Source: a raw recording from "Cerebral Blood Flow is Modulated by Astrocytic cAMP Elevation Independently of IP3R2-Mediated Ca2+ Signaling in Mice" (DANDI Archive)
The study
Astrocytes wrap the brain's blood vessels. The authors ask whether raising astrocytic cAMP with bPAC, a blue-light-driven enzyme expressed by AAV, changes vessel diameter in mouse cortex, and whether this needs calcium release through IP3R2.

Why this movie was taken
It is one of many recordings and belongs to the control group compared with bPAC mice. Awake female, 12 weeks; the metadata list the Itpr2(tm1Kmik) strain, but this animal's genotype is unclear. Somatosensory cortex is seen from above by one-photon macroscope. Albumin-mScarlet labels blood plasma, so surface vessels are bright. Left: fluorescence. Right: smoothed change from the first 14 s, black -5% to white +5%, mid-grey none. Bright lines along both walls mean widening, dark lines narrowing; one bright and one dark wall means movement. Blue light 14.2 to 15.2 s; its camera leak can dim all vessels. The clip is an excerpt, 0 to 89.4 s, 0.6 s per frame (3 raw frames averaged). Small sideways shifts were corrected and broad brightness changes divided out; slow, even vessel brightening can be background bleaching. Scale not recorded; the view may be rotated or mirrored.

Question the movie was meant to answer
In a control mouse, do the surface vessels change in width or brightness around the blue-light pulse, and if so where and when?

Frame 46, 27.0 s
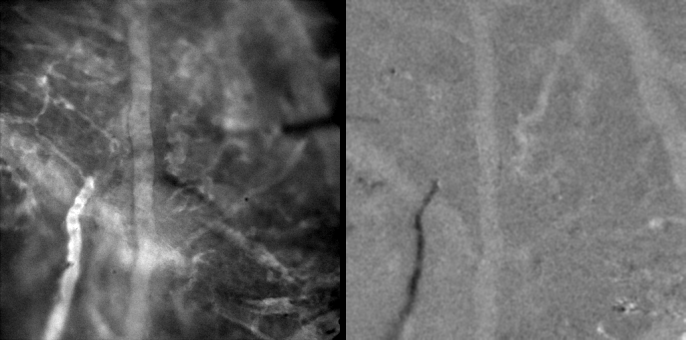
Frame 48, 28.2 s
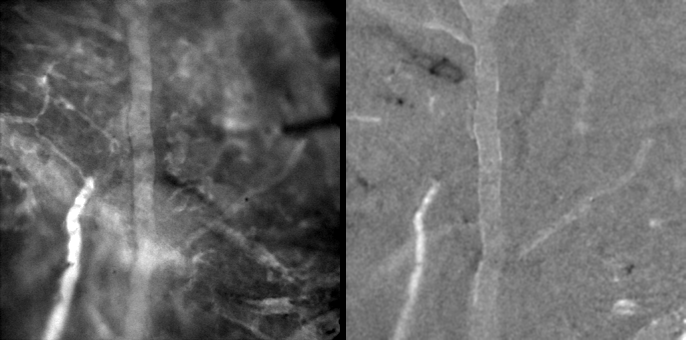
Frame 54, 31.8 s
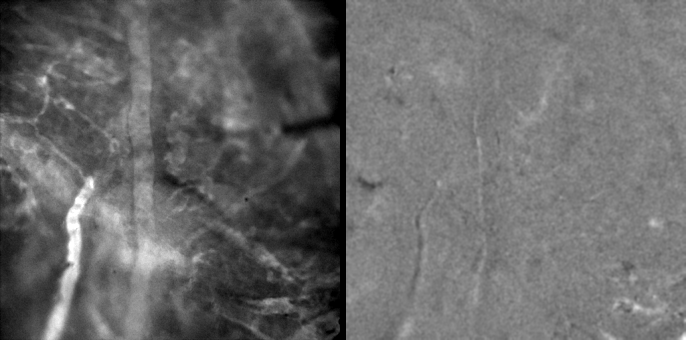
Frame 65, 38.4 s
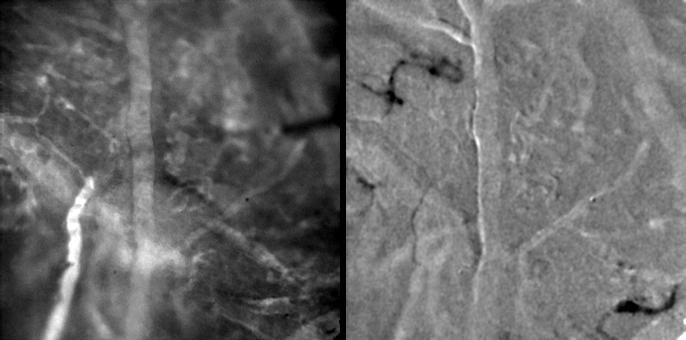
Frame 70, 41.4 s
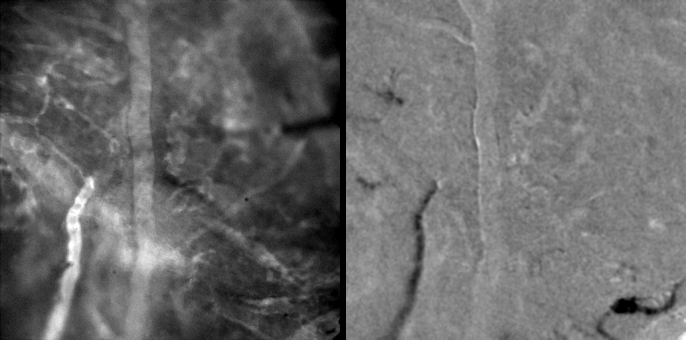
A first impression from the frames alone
A small vessel segment loses its plasma signal just before the first trunk widening and stays dark for over 60 s. Seen: the segment has no stable dark mark at 22.8 or 25.2 s. Only faint, changing marks lie near there at 6 to 10 s. From 27.0 s it is clearly dark and is still dark in every contact-sheet frame to 89.4 s, while neighbouring vessels swing within seconds. The notes do not mention it. Established: albumin-mScarlet is excluded by blood cells, and cortical capillaries can stall. Inference: a cell plug (packed red cells or a leukocyte) may have lodged here, or the segment may have partly collapsed. The onset falls within about 2 s of the first shared filling and trunk widening, so a brief flow or pressure disturbance could have set it, but the coincidence occurs once.

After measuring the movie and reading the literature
A tiny vessel stretch dims and stays dim
In one awake control mouse, one very short piece of small vessel lost part of its plasma glow within about a second and stayed dimmer for the remaining minute, which would fit blood cells gathering in it, although the movie cannot show whether flow stopped.

What would settle the cause cannot be tested here: no flow, cells or depth are resolved, and no other opened movie is known to show this field. What follows is one event in one segment of one animal.

The segment, a small comma at the left margin, does dim and stay dimmer. Against its surroundings it fell from -0.23% to -1.59% between 26.4 and 27.6 s, then settled near -2.2 to -2.4% to the end of the clip. Background light makes these percentages small; about 39% of local contrast was lost in the left limb and 15% in the right. It is not empty, so 'loses its plasma signal' overstates it.

With an identical statistic, 0 of 10416 overlapping placements elsewhere in the movie gave such a lasting step. In-plane shift was below about 0.15 px with no bright partner, and local focus terms show no step. Movement in depth of the segment's own layer remains possible. Frame averaging, display smoothing and broad division would not create a sharp local loss seen in both panels, but the excerpt hides any recovery.

Several measurements go against a clean, lasting block. There was a further drop at about 35 s, a brief partial return at 57-58 s, slow loss after 80 s, and an earlier drop at 6-7 s that partly recovered. Two small spots elsewhere brightened lastingly, but their changes hardly track this segment (correlations -0.21 and -0.08), so redistribution between them is not supported.

The likeliest cause is partial replacement of plasma by blood cells, through packing, slow flow or a lodged cell. This is inferred. Partial narrowing would look much the same, and the vessel may be cortical, dural or calvarial.

The link to trunk widening is weak. The segment was dimming at 27.0 s with trunk width still at baseline; width rose at 27.6-28.2 s, although trunk brightness had risen from 25.8 s. The 6-7 s drop came without widening. The nearest opened paper reports fewer stalls around dilations.

The mask scan found no similar event in 0 of 5 other movies, but it is tuned to one shape. A pixel step map listed 26 dark sites in three of them; most were not inspected individually. Absence elsewhere is thus shown only for this size and shape.

The record does not mention it; the paper was not found. Spontaneous stalls lasting seconds, sometimes minutes, are known. At most this is one long, partial example of a known kind.

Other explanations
1. Partial narrowing or collapse, about 20%. For: a vessel near the resolution limit would also just dim. Against: the profile does not clearly narrow. Not separable here.
2. Axial movement of one layer, about 10%. For: awake animal, poor window, bright edge next to a dark patch. Against: local gain and blur terms show no step and predict at most 0.06%. These come from the neighbourhood, so movement of the segment's layer alone is not excluded.
3. Other local change (overlying material, bleaching, processing), about 7%. Against: sharp onset, present in both panels.
4. Plugging set off by the trunk's widening or pressure, about 8%. For: close timing once. Against: order, the 6-7 s drop, and published stalls falling around dilation.
Location is a separate open question: the segment may be cortical, dural or calvarial.
Could making the movie have produced it? Averaging 3 frames limits timing to 0.6 s but cannot make a lasting local loss. The display smoothing softens edges; the first-14-s reference includes the early bright phase (0-6 s), so changes are shifted slightly, not created. Dividing out broad changes acts on larger areas, and the loss is visible in the left panel too. The excerpt (raw frames 255-704 of 1600) hides whether it recovers or happened before. Raw frames were not available.

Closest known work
Nearest: PMC10495839 (opened, passages), Bessel-beam two-photon imaging of capillary stalls in mouse cortex. Same: spontaneous flow interruptions; incidence 13% of capillaries in 10 min at 4-8 months. Differs: capillaries resolved; most events under 8 s; stall prevalence fell around large dilations. Left as new: only one long, partial, unresolved dimming seen by one-photon plasma imaging.
PMC12340613 (opened, passages): stalls in awake healthy mice lower oxygen; says stalls can last minutes. Differs: flux and oxygen measured.
PMC9204343 (opened, passages): recanalisation of plugged capillaries; cites brief and lasting spontaneous obstructions. Differs: plugs induced by microspheres.
PMC11249390 (opened, passages): OCT stalls and fluorescence transit time in inflammation. Differs: no one-photon single-segment event.
PMC9606131 (opened, passages): albumin-fusion plasma label; red cells are dark gaps in capillaries. Same contrast mechanism; no stall in the passages read.
PMC6501506 (OCT capillary stalls): tried, not in the open collection.

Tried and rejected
In-plane shift: rejected. Neighbourhood focus change: no step. Noise at this size and shape: 0 of 10416 placements. Simple drift from the start: poorer fit than a step, but slow later loss is real. Trunk widening as trigger: not supported. Blue light: no step during the pulse; onset about 12 s after it ended. Complete signal loss: rejected. Coupling to the two brightening spots: correlations -0.21 and -0.08, not supported.

